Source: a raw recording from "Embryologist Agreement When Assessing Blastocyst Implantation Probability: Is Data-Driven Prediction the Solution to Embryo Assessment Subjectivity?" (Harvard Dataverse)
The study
The deposit holds 143 time-lapse recordings, each of one human IVF embryo. Its spreadsheets show that embryologists and a model graded the videos for implantation probability, and that three embryologists gave morphology (Gardner) scores. There are no treatment or control groups.

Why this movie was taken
It is one recording of the collection, not chosen for what it shows; its grade and outcome are not given. One living embryo lies in a round culture microwell of a time-lapse incubator (EmbryoScope-type, inferred). Grey is label-free transmitted light at one focal plane; the large ring is the well wall. No stimulus or treatment is recorded; insemination method and culture conditions are unknown. 463 frames, about 15.0 min apart, run from 0.8 to 116.2 h on the instrument's clock (zero inferred: insemination); frame 100 = 25.5 h, 200 = 50.6 h, 300 = 75.5 h, 400 = 100.5 h. Pixel size is not recorded. Frames were resampled to even steps, so a few repeat; a later part with no embryo in view was cut. The compressed video was shrunk, its corner labels blanked, and not registered. Abrupt whole-field changes of position, focus or brightness are probably from the instrument or dish handling.

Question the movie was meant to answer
How does this embryo's appearance change over its time in culture, and when do any changes occur?

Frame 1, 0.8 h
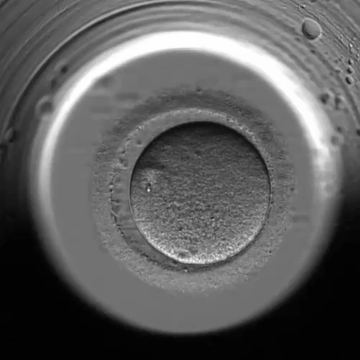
The cell here is a human egg at the very start of development, still a single sphere of finely granular cytoplasm. The zona pellucida, a glycoprotein coat, surrounds it, and a fluid-filled perivitelline space lies between the two, wider on one side and speckled with small granules along the zona's inner edge. No cumulus cells cling to the coat. Eggs are stripped for sperm injection, so ICSI is likely if the clock starts at insemination, but the method is not recorded.

In human eggs generally, sperm PLCζ triggers calcium oscillations that release meiotic arrest. The egg extrudes a second polar body, and two pronuclei form, meet and break down before the first cleavage at roughly a day. Stored maternal RNA and protein drive the early divisions; the embryonic genome takes over mainly around the 4- to 8-cell stage, followed by compaction and blastocyst formation. The recording can show when this embryo reaches each step, or whether it stalls.

At 0.8 h no pronucleus or cleavage furrow is visible, as expected this early, so fertilization cannot yet be confirmed. No polar body is clear in this focal plane. One small refractile body sits in a paler patch near the cortex, probably a lipid or lipofuscin inclusion.

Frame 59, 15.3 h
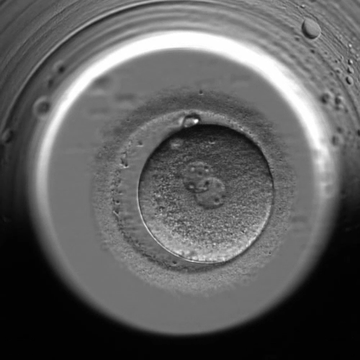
The egg has become a zygote: it now holds two pronuclei pressed together, consistent with normal fertilization by one sperm. A polar body appears beside the egg between 0.8 and 3.3 h, timing that fits the second polar body and so completion of meiosis II, though rotation of the first into focus could look the same. The egg also shrinks slightly, widening the perivitelline space.

Faint pronuclei are recognizable by 8.0 h, on the polar-body side, and sharpen and enlarge by 10.5 h. They then move together toward the cell centre by 15.3 h. In other zygotes, dynein carries pronuclei along microtubules, and nuclear import swells them while DNA replicates. The small round bodies inside are nucleolar precursors, several lying near the shared border, where chromatin typically gathers before mitosis.

Granules withdraw from part of the cortex by 12.8–15.3 h, leaving a clearer rim, probably as microtubules draw organelles inward. Both pronuclear envelopes remain intact.

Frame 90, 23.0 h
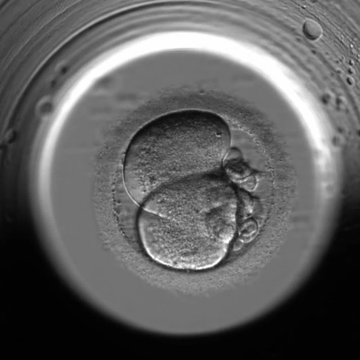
The zygote enters mitosis and completes its first cleavage, and only then sheds cytoplasm as fragments. The pronuclei stay side by side without fusing. They are still outlined at 19.3 h and gone by 19.8 h: their envelopes have broken down, probably under rising CDK1–cyclin B activity. Granules now fill the previously clearer cortical rim, consistent with microtubules reorganizing from the interphase array into a spindle.

The cell remains a sphere at 21.8 h while, presumably, the parental chromosomes align. In other human zygotes, two spindle arrays can initially keep the parental genomes apart. An actomyosin furrow is cutting in at 22.0 h, and two large, overlapping, smooth-surfaced blastomeres lie there by 22.3 h, fairly early for a human embryo.

Fragments first appear at 22.5 h and multiply by 23.0 h, clustered at one end of the cleavage plane where the lower blastomere's surface buckles. Shedding therefore follows the main cut, suggesting continued cortical contraction and blebbing rather than a messy furrow. They look anucleate, though polar bodies may be among them. No nuclei are visible yet, so chromosome segregation cannot be judged, and a third overlapping cell cannot be excluded.

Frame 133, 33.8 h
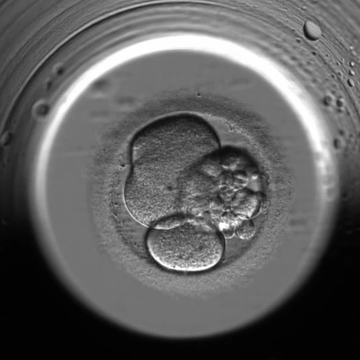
The embryo steadies itself after a turbulent first division, spends about nine hours in a second interphase, then begins its next cleavages. From 23.3 to 24.3 h a deep crease cuts into the smoother blastomere from the fragment side, like an extra furrow. It smooths out by 24.8 h without splitting the cell, and the pair settles on a new axis. A passing cortical contraction fits best, and the relaxed two-cell outline weakens the earlier possibility of a hidden third cell.

The smoother blastomere rebuilds a single nucleus with several nucleolar precursors by about 24 h, so no multinucleation is seen there. This nucleus persists through 31.8 h and is gone by 32.3 h, fitting envelope breakdown. The other cell's nucleus is masked by fragments, now overlapping it and rounding up individually as membrane-bound cytoplasm relaxes.

The fragment-covered blastomere appears to divide first: at 33.3 h a smooth, smaller cell has separated at its lower side, with a probable sister beneath the fragments. The other blastomere is elongated and notched at 33.8 h, probably by an actomyosin furrow still closing. That suggests at least three cells, heading for four. The roughly 11 h cycle is normal for human embryos, so fragmentation has not blocked division.

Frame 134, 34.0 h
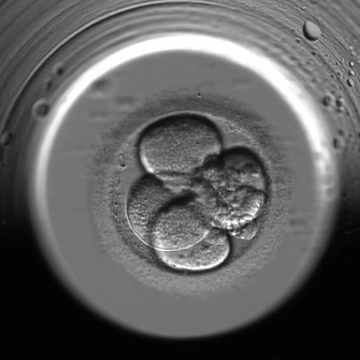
The smooth blastomere finishes its second cleavage within about 15 minutes, bringing the embryo to what looks like four cells. The notch seen at 33.8 h has become a deep cleft separating two similar-sized daughters, confirming that it was a closing furrow. An actomyosin ring normally drives such rapid ingression, while new membrane is added to the dividing surface. Faint streaks still join the daughters near the embryo's centre. They may be stretched or folded membrane around a remaining intercellular bridge, so final separation cannot be judged.

The daughters round up as they part, and the lower cell now extends well under one of them, so the cells are rearranging within the zona. The fourth cell, beneath the fragments, has a rounder outline and a newly wrinkled surface, probably from cortical contraction around its own division. The two sister blastomeres have therefore divided almost synchronously, leaving only a brief three-cell stage. No new nuclei are visible, so chromosome segregation remains unknown.

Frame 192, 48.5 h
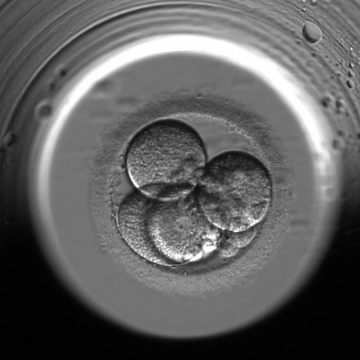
The embryo completes its second round of cleavage and stays at four cells throughout the next 14.5 hours. The streaks between the newest daughters are gone by 36.5 h, replaced by a lens-shaped overlap, so the daughters have probably separated. By then the lower cell has shifted inward and the four overlap at different depths, a compact packing that cortical tension, adhesion and zona confinement would favour. The fragment-covered cell loses its wrinkles, consistent with its cortex relaxing after division.

Little moves from 36.5 to 46.0 h. Faint nucleolus-like dots in the upper and lower-middle cells suggest interphase nuclei, though not clearly enough to exclude multinucleation. DNA is presumably replicating; in human embryos, major genome activation begins around the coming division.

By 48.5 h the upper and fragment-covered cells are rounder, perhaps as mitosis begins, and dots are no longer distinct in the upper cell. The lower-middle cell still shows a nucleus-like disc, so it probably lags behind. A small displacement at 47.5 h may also have changed which depth is sharp. No furrow is visible. Fragments persist between the cells without obvious increase.

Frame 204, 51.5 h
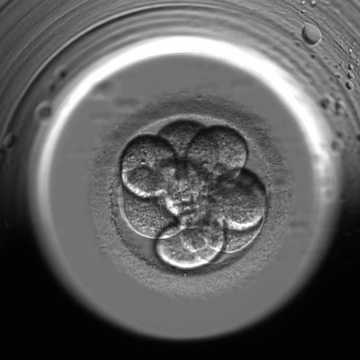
The embryo goes through its third round of cleavage as a brief burst, passing from four cells to probably eight in about two and a half hours. The fragment-covered blastomere has split by 49.5 h and the upper one by 50.5 h. These were the two cells that had rounded and lost their nuclear dots, which supports the earlier suspicion of mitosis. The lower blastomere is still whole and the central one elongated at 51.0 h; by 51.5 h the lower cell has separated into two, and the central one has probably divided too. Seven or so outlines plus a crowded centre make the exact count uncertain.

The neighbours shift with each division, probably because rounding and furrowing push cells around inside the fixed zona. Daughters are smaller because cleavage partitions existing cytoplasm without growth. This cycle took roughly 15–17 h, longer than the last, as expected near major genome activation. Some fragments remain between cells. No compaction is visible.

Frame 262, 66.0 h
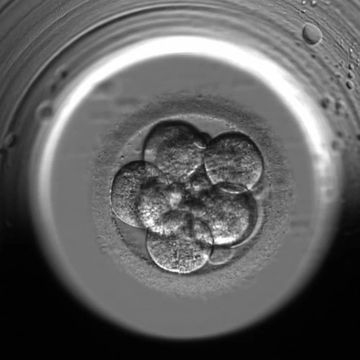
The embryo settles into a third long interphase, holding at about eight cells without compacting. The larger rearrangements come before 54.0 h, when the new daughters shift into a tighter, layered packing with broad overlaps between upper and lower cells. Relaxation of the cortex after division, adhesion and the confining zona probably drive this.

The packing then barely changes, but the whole cell mass turns slowly clockwise inside a stationary zona, by roughly 12 degrees between 54.5 and 65.8 h. The cells are presumably replicating DNA and using newly made embryonic transcripts, though no nucleus is clear enough to confirm interphase or rule out multinucleation. Fragments persist in the central cavity and at the edge, one against the zona beside the right-hand cells and another beside the lowest cell, with no obvious loss or resorption.

By 66.0 h the two upper cells stand apart with sharper, rounder outlines. The slow turning accounts for much of the neighbours' shift; mitotic rounding or a change in depth could explain the sharper outlines, and no furrow is visible. Every boundary is still distinct, so the E-cadherin adhesion and cortical tension that flatten cells together at compaction have not visibly taken hold, which is ordinary for this age.

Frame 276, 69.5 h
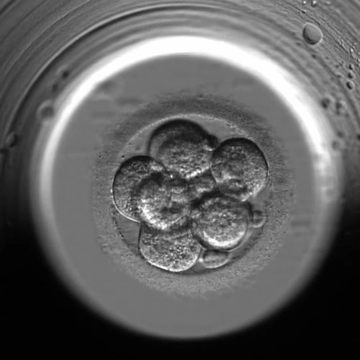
The embryo stays in its long interphase at about eight cells, and the blastomeres keep turning together inside a zona that stays still. The mass rotates clockwise by another 8–9 degrees in 3.5 hours, about twice the earlier pace, while the granules on the zona's inner edge do not move. This is the cell mass slipping within its coat, not a moved dish. The force is unknown; small cortical contractions and shifting contacts between neighbours are plausible.

An edge fragment slides along the zona with the cells. It is the one seen beside the right-hand cells since about 52 h, now sharper, so it has been carried round rather than newly shed.

The two upper cells are still whole with no furrow, which weakens the suggestion of mitotic rounding at 66.0 h; turning and a change in depth or packing now fit better. The lower-right cell looks rounder by 69.5 h, perhaps shifting over a neighbour beneath it. Cell borders remain sharp and gaps stay open, so compaction has not begun.

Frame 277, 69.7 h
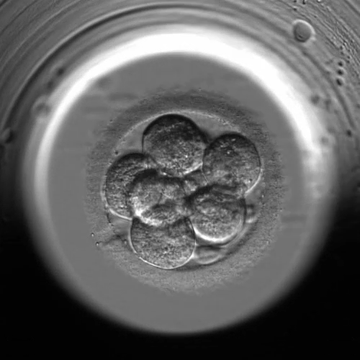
The embryo's coat has been opened. At 69.7 h a narrow, straight channel crosses the zona beside the lowest cell, with tiny beads at its outer mouth; 15 minutes earlier the zona there was unbroken. The well and embryo jump together in the same step, as when a dish is taken out and returned, so the opening was very probably made by hand, most likely with a laser. Clinics open the zona on day 3 so that trophectoderm later herniates for biopsy (PMC11854799, PMC9883889). No procedure is recorded here, but another embryo of this collection gains a similar channel at its own dish jump near 73 h, which argues against an old injection track coming into focus.

The cells themselves show no division: about eight separate blastomeres remain. The optical slice has changed, so the crisper upper and lowest cells and the fainter edge fragments reflect depth, not rounding or resorption. The lower-right cell shows a second contour outside its bright rim, which strengthens the idea of a neighbour beneath it.

Boundaries are still distinct, so the adhesion and cortical tension that drive compaction have not visibly flattened the cells together.

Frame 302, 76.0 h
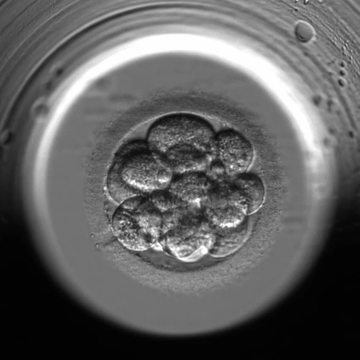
The embryo ends its third long interphase and enters the fourth round of cleavage, passing from about eight cells to at least eleven or twelve. It holds steady through 71.7 h. By 72.7 h the upper-right blastomere has been replaced by smaller cells, which lie apart by 74.0 h. The large lower-right cell is still whole at 74.0 h but has given way to two by 75.0 h. By 76.0 h the lowest cell has probably divided too, as smaller cells now occupy its place. The cycle lasted roughly 21–25 h, but the divisions are staggered over more than three hours, so the blastomeres are losing synchrony, as is usual once embryonic transcription replaces maternal stores.

The pale contour beneath the lower-right cell remains after that cell divides, supporting a separate neighbour there. The top cell has broadened beneath the zona by 76.0 h, with a smaller outline below it, perhaps a division or crowding. Small fragments persist. Borders remain scalloped, so compaction has not visibly begun.

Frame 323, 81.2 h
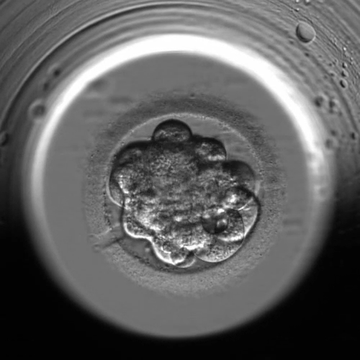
The embryo finishes a burst of division and begins compaction, becoming an early morula. The broad top cell has given way to two smaller cells by 76.7 h, so its widening was probably division rather than crowding. Blastomeres are still separately outlined at 77.7 h. Their inner borders then fade from 78.7 h and are mostly lost by 81.2 h, as the mass draws in and opens space beneath the zona.

In human embryos, actomyosin tension at the free surfaces drives this, while E-cadherin contacts hold the spreading cells together. The top cell shows this as it sinks, leaving a progressively smaller dome exposed. Several peripheral cells still bulge, so compaction is partial, and it is unclear whether they will join or be excluded.

A sharp-edged sphere appears among the lower-right cells by 79.5 h and is larger by 80.2 h. It is probably a vacuole, though a fluid pocket between cells or a fragment is possible; calling it a blastocoel would be premature.

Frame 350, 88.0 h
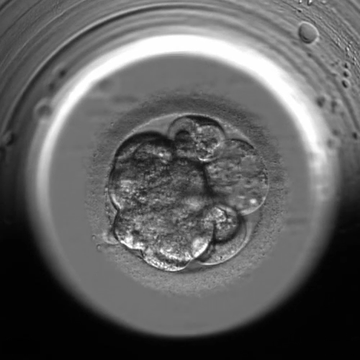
The embryo compacts incompletely, splitting into a tight morula and a group of excluded cells. In the main mass, blastomere borders fade and the top dome sinks almost flush by 85.7 h, as cortical tension and adhesion draw that cell in. A sharp cleft then separates this mass from several rounded cells along its right flank, so they have probably failed to adhere or generate matching tension. In other human embryos, excluded cells sampled from blastocysts had lost many chromosomes (PMC5575028), which this movie cannot test.

The excluded cells look abnormal inside. Several clear spheres appear among them at 83.5–84.7 h, strengthening the vacuole reading, then largely disappear as one cell enlarges, smooths and pales by 88.0 h. Its vacuoles may have merged or emptied as it took up water, perhaps through failing ion control. A fluid cavity beneath a thin cell is possible, but the granular interior makes an early blastocoel uncertain. The swelling probably pushes the neighbouring upper cells round beneath the zona and crowds the morula against the opposite side.

There, from about 87.7 h, a peripheral cell of the main mass begins to bulge into the zona channel opened at 69.7 h, probably squeezed in by this crowding.

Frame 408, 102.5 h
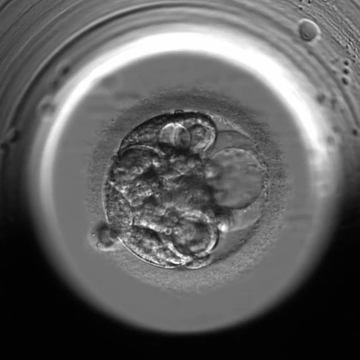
The embryo tightens its morula, squeezes tissue through its opened zona, and then begins to separate a flattened outer layer from inner cells. The bulge in the zona channel fills it by 89.3 h and passes the outer mouth by 90.5 h, where it persists as a rounded bead continuous with the main mass. That is herniating cell or cytoplasm, not debris.

The excluded cells lose and regain volume. Between about 93.8 and 94.0 h the pale right-hand cell shrinks abruptly around a large clear sphere, and in the same step the lower-right cell turns mostly clear. The well stays put, so this is a real change, perhaps a leak or a contraction. The pale cell has refilled by 96.2 h, so a membrane still holds fluid there, which weakens simple degeneration. It then leaves a smaller, smooth sphere with thin membranes around it. This still suits a vacuolated cell, but a separate fluid sac cannot be excluded. By 100.0 h a sphere like that of the lower-right cell overlaps the morula, perhaps engulfed or simply overlying it.

A granular upper cell, also carrying vacuole-like spheres, stands apart by 95.2 h, then spreads over the mass from 97.7 h. By 102.5 h crescent-shaped cells line the zona and inner borders reappear. Outer cells of other embryos polarize and stretch this way as trophectoderm forms, but fate is untested here.

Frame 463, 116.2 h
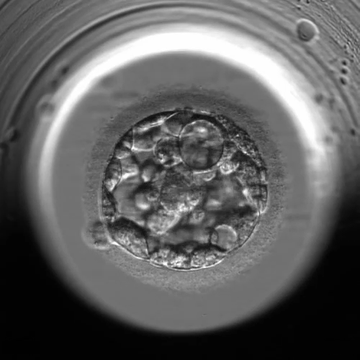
The embryo becomes a blastocyst, starts hatching through its zona opening, then abruptly collapses and partly re-expands. The smooth sphere in the pale compartment loses its outline between 104.7 and 106.2 h, and its remnants are pressed against the zona as the dense mass spreads. Clear fluid opens inside that mass at about 109.7–110.2 h, so the blastocoel forms there rather than from the pale cell, though some of its fluid may have joined in. By 111.7 h thin cells line most of the zona. In other blastocysts, trophectoderm Na⁺/K⁺-ATPase drives water inward while tight junctions prevent leakage.

From about 112.5 h the bead outside the zona swells into a large sac, as expected when trophectoderm herniates under pressure. Between 114.7 and 115.0 h the sac empties and the embryo pulls away from the zona, while the well stays still. Leaking junctions, a tear in the sac or contraction could cause this; none is visible. Spontaneous collapse is common in human blastocysts and usually followed by re-expansion (PMC10546075).

By 116.2 h the embryo again presses on much of the zona, with cells crowding the cavity and a small bead still outside. Hatching has begun but is far from complete, and the zona has kept its diameter. A central granular clump may be inner cell mass, but its fate is untested. Vacuole-like spheres remain.

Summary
A human egg uses maternal stores for its first divisions, then its own genome, cell adhesion and ion pumping to build a blastocyst. This egg showed two apposed pronuclei by 15.3 h, which were gone by 19.8 h. It was two cells by 22.3 h and shed fragments from 22.5 h. It reached about four cells at 34.0 h and probably eight at 51.5 h. Each division burst was short and followed by a long interphase, with cytoplasm partitioned inside the zona pellucida. At 69.7 h a channel appeared across the zona, very probably a deliberate opening.

The next divisions began by 72.7 h and were staggered. Blastomere borders faded from 78.7 h to 81.2 h as contacts spread, presumably under actomyosin tension and E-cadherin adhesion. Compaction was incomplete: a vacuolated group stayed outside the main mass, swelled, abruptly shrank at 94.0 h and refilled. Meanwhile tissue from the main mass squeezed into the zona channel from 87.7 h. Flattened outer cells appeared by 102.5 h, a cavity opened at about 110 h, and thin cells lined most of the zona by 111.7 h. The blastocyst herniated widely, collapsed between 114.7 and 115.0 h, and had partly re-expanded by 116.2 h, with large clear spheres and a possible inner cell mass.

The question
The movie answers this clearly for the main sequence and partly for details. The embryo changed from zygote (pronuclei clear at 15.3 h) to two cells (22.3 h), about four (34.0 h), probably eight (51.5 h), at least eleven or twelve (76.0 h), a partly compacted morula (81.2 h) and an irregular blastocyst (cavity from about 110 h). Quieter periods lay between these, notably 36.5–46.0 h and 54.0–63.5 h, the second with slow turning of the cell mass.

Overlap in one focal plane leaves cell counts after four uncertain. Swollen excluded cells mimic a blastocoel from 88.0 h, so a small earlier cavity cannot be excluded. The frames cannot establish chromosome content, cell fate or implantation potential.

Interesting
1. The zona channel appears between two successive frames, together with a jump of the dish, and the embryo later herniates through it. Another embryo of the collection does the same near 73 h, while two without a jump show no such channel. An artificial opening is close to certain; a laser, for assisted hatching or biopsy, is the likely tool. It also means that the hatching site here says little about natural hatching. Procedure records would settle it.

2. The excluded cells became vacuolated, swelled, shrank within 15 minutes and refilled. Exclusion could remove abnormal cells, or fragmentation at first cleavage could have damaged that lineage. The exclusion is moderately certain; its cause is unknown. Lineage tracing in donated embryos, with separate sequencing of excluded and retained cells, would test both ideas.

3. The blastomeres turned together by about 20 degrees within a stationary zona from 54.5 to 69.5 h, faster toward the end. The slip is well supported, but its driver and any effect on later cell contacts are unknown. Three-dimensional tracking, with myosin inhibited in donated embryos, would show whether contractility drives it.

